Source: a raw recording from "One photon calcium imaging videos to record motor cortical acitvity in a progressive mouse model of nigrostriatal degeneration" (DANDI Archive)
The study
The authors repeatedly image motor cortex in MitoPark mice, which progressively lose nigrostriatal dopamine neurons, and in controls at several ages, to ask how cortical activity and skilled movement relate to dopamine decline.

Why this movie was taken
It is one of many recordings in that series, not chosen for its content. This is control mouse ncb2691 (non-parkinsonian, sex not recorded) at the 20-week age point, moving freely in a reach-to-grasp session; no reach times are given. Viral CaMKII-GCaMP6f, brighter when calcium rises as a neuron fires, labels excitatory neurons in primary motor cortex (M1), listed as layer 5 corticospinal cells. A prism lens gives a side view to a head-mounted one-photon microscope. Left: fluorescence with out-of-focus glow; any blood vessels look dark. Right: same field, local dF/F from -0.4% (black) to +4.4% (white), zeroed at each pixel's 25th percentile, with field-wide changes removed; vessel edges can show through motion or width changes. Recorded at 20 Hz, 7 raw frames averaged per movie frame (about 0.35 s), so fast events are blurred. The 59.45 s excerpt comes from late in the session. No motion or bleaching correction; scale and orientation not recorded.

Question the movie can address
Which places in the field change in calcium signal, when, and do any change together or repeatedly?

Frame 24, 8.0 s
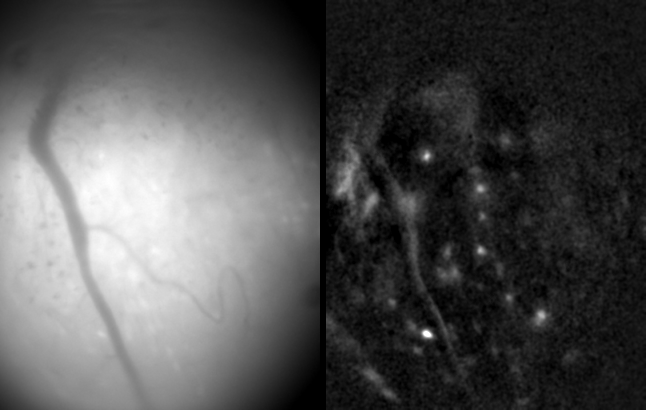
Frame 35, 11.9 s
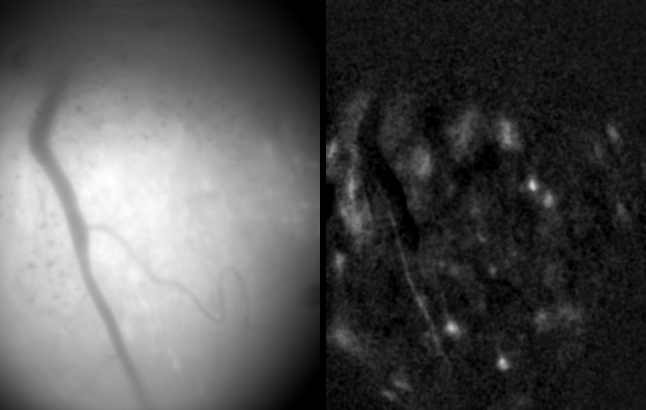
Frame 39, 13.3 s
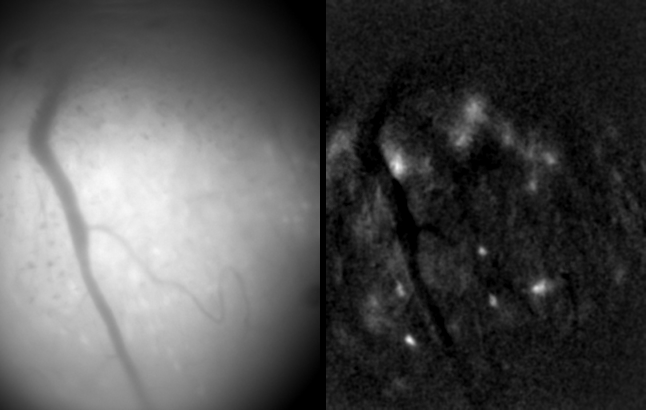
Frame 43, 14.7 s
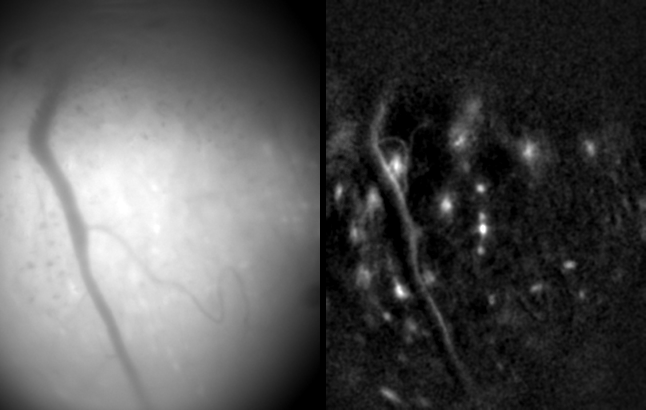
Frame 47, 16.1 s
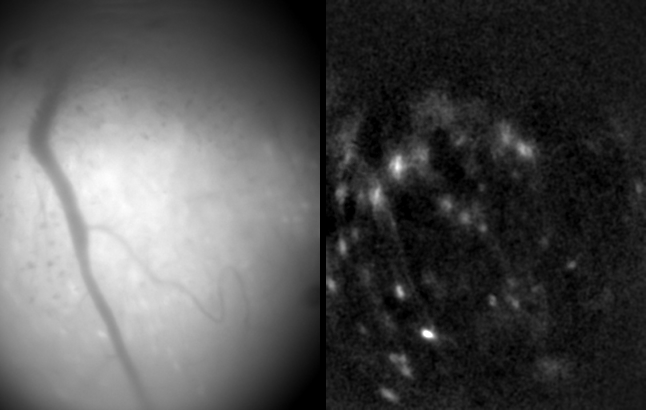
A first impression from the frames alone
The row at 8 s and the line at 14-15 s appear to share the same aligned sites. Seen: at 8.0-8.4 s and again at 14.7-15.0 s, small sources lie on one narrow straight line. At least three positions appear to match, with one further member dominating only at the second time. Members later recur singly or in subsets, for example at 22.0, 26.9, 30.4, 40.6, 56.0 and 57.4 s. The notes treat the two as separate rows. Their different timing favours several sources over one uniformly active dendrite. Inference: this could be a radial file of neurons with partly shared input, or local hot spots along one or a few apical dendrites seen side-on through the prism. The two readings imply very different numbers of active cells.

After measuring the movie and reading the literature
Aligned cortical spots recur, partly independent
Three small spots on a straight line in one mouse's motor cortex light up at the same places at 8 s and again at 14-15 s, joined by a fourth, but this whole group fires together in only two episodes and at least one member usually fires alone, so several nearby cells are more likely than one nerve fibre.

What could not be shown comes first. No test here identifies cells, lineage or shared input; the raw 20 Hz data and structural images were not available. Registration to 16 weeks is marginal, and matched cells have no stable correlations (r=0.02).

What is seen. At 8.0-8.4 s three compact sources, and at 14.4-15.0 s four, lie on a near-vertical line about 62 px long. All 3 shared sites keep their centres within 1.3 px, with image shift at most 0.4 px. The notes' two rows are one set of sites.

The group flashes together in 2 epochs of at least three members, and in 1 with all four. D is alone in 6 of its 10 epochs; A lacks B in 4 of 6. So D is not simply part of one process with A, and several sources are favoured. This is weaker for the others: B was never alone (0 of 3), and the C site is ambiguous. Its centre lies 1-2 px up-left from frame 56 on, compared with 42-46, well beyond A's scatter of about 0.3 px, and an oblique process appears there only later. Two overlapping sources probably share that site. The A-C correlation outside the discovery epochs (0.39) may therefore involve another source than the row's C. A mixture of cells and a thin process is a real rival (0.2), helped by faint filling between members.

Is it special? With discovery epochs removed, mean r is 0.16 (p=0.011). At least one repeating straight quad appears in 37% of permutations, yet both movies of this mouse have some excess (main: repeating 3 vs 0.53, p=0.03; 16 weeks: co-active 5 vs 1.08, p=0.002). Many quads overlap, so these are not independent counts. Vertical pairs are not better correlated, and 0 of 4 other mice show an excess in the same test. The claim is limited to one file in one mouse.

Could processing have made it? The 25 px blur subtraction can darken surroundings and, with removal of field-wide change, distort gaps and correlations; 7-frame averaging (0.35 s) can make nearby events look simultaneous and hides onset order; out-of-focus one-photon light projects different depths onto one line; a 59 s excerpt gives few epochs. None readily creates compact spots recurring within 1.3 px, but each could exaggerate apparent alignment or synchrony.

Nearest work opened: lasting ensembles in visual cortex (PMC8376248). The source paper's passages read do not describe aligned files. What is left is a confirmed local example with an ordinary reading favoured: several neighbouring sources, occasionally co-active.

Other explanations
1) Mixture: some cells plus a thin process, or bright points on it, among A, B and compact C: about 0.2. For: C-D residual 17-24 over a four-Gaussian fit, z 1.9-3.5 (but 3.1 also at frame 57); 16-week A-B gap z 3.6-6.3 at 107-109 and 5.1-9.1 at 156-157; B never alone. Against: 20-week A-B gap z only 0.8-1.9 at 42-44.
2) All four on one apical dendrite as hot spots: about 0.06. For: narrow line, gap signal. Against: D alone 6 of 10; published sibling tuft branches correlate about 0.92 with under 3% branch-specific transients (PMC6974354; V1, not this preparation).
3) Radial file with special shared input: about 0.08. For: above-shuffle correlation, quad excess in both movies of this mouse (p=0.03 repeating; p=0.002 co-active at 16 weeks). Against: vertical pairs show no higher correlation (-0.025, -0.020); lineage and input untested.
4) Motion, drift or vessel artefact for A, B and D: under 0.02; places fixed to 1.3 px, shift at most 0.4 px.
5) Processing: see full report; cannot place four compact spots, but can alter gaps and apparent synchrony.

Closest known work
Nearest, passages opened: PMC8376248, co-active ensembles in mouse visual cortex L2/3 lasting up to 46 days; same: small groups re-firing; differs: two-photon, other area and layer; I saw no straight-file analysis in the passages. PMC13252005 (passages opened): same data and pairwise correlations; no alignment analysis found. PMC7162653 (passages opened): radially related neurons preferentially connected across layers; patch-clamp, no in vivo co-activity. PMC6974354 (passages opened): L5 dendrites mostly global. PMC13537764 (passages opened): L5 tuft and soma imaging in frontal cortex, no such row found. L5 microcolumn work (Maruoka) is from memory; no searches were left. What remains new is one local example in M1, not a rule.

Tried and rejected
Fixed onset order: order differs. Preferred vertical direction of correlations in six movies: no consistent excess. Looser quad scan: 6 vs 1.5, p=0.027, repeats 5 vs 0.7 (no permutation reached it), weaker with members at least 10.5 px apart. Scale-search registration: 16 of 52 matches vs 11-14 in three controls, not decisive. Oblique process of C as proof that C is a soma off the row: withdrawn, since it is weak or absent at 42-43 and the later spot is displaced. Two-component NMF of the C site: one component cut unexplained energy only from 0.066 to 0.038 and did not separate the epochs cleanly, so it does not prove two sources.

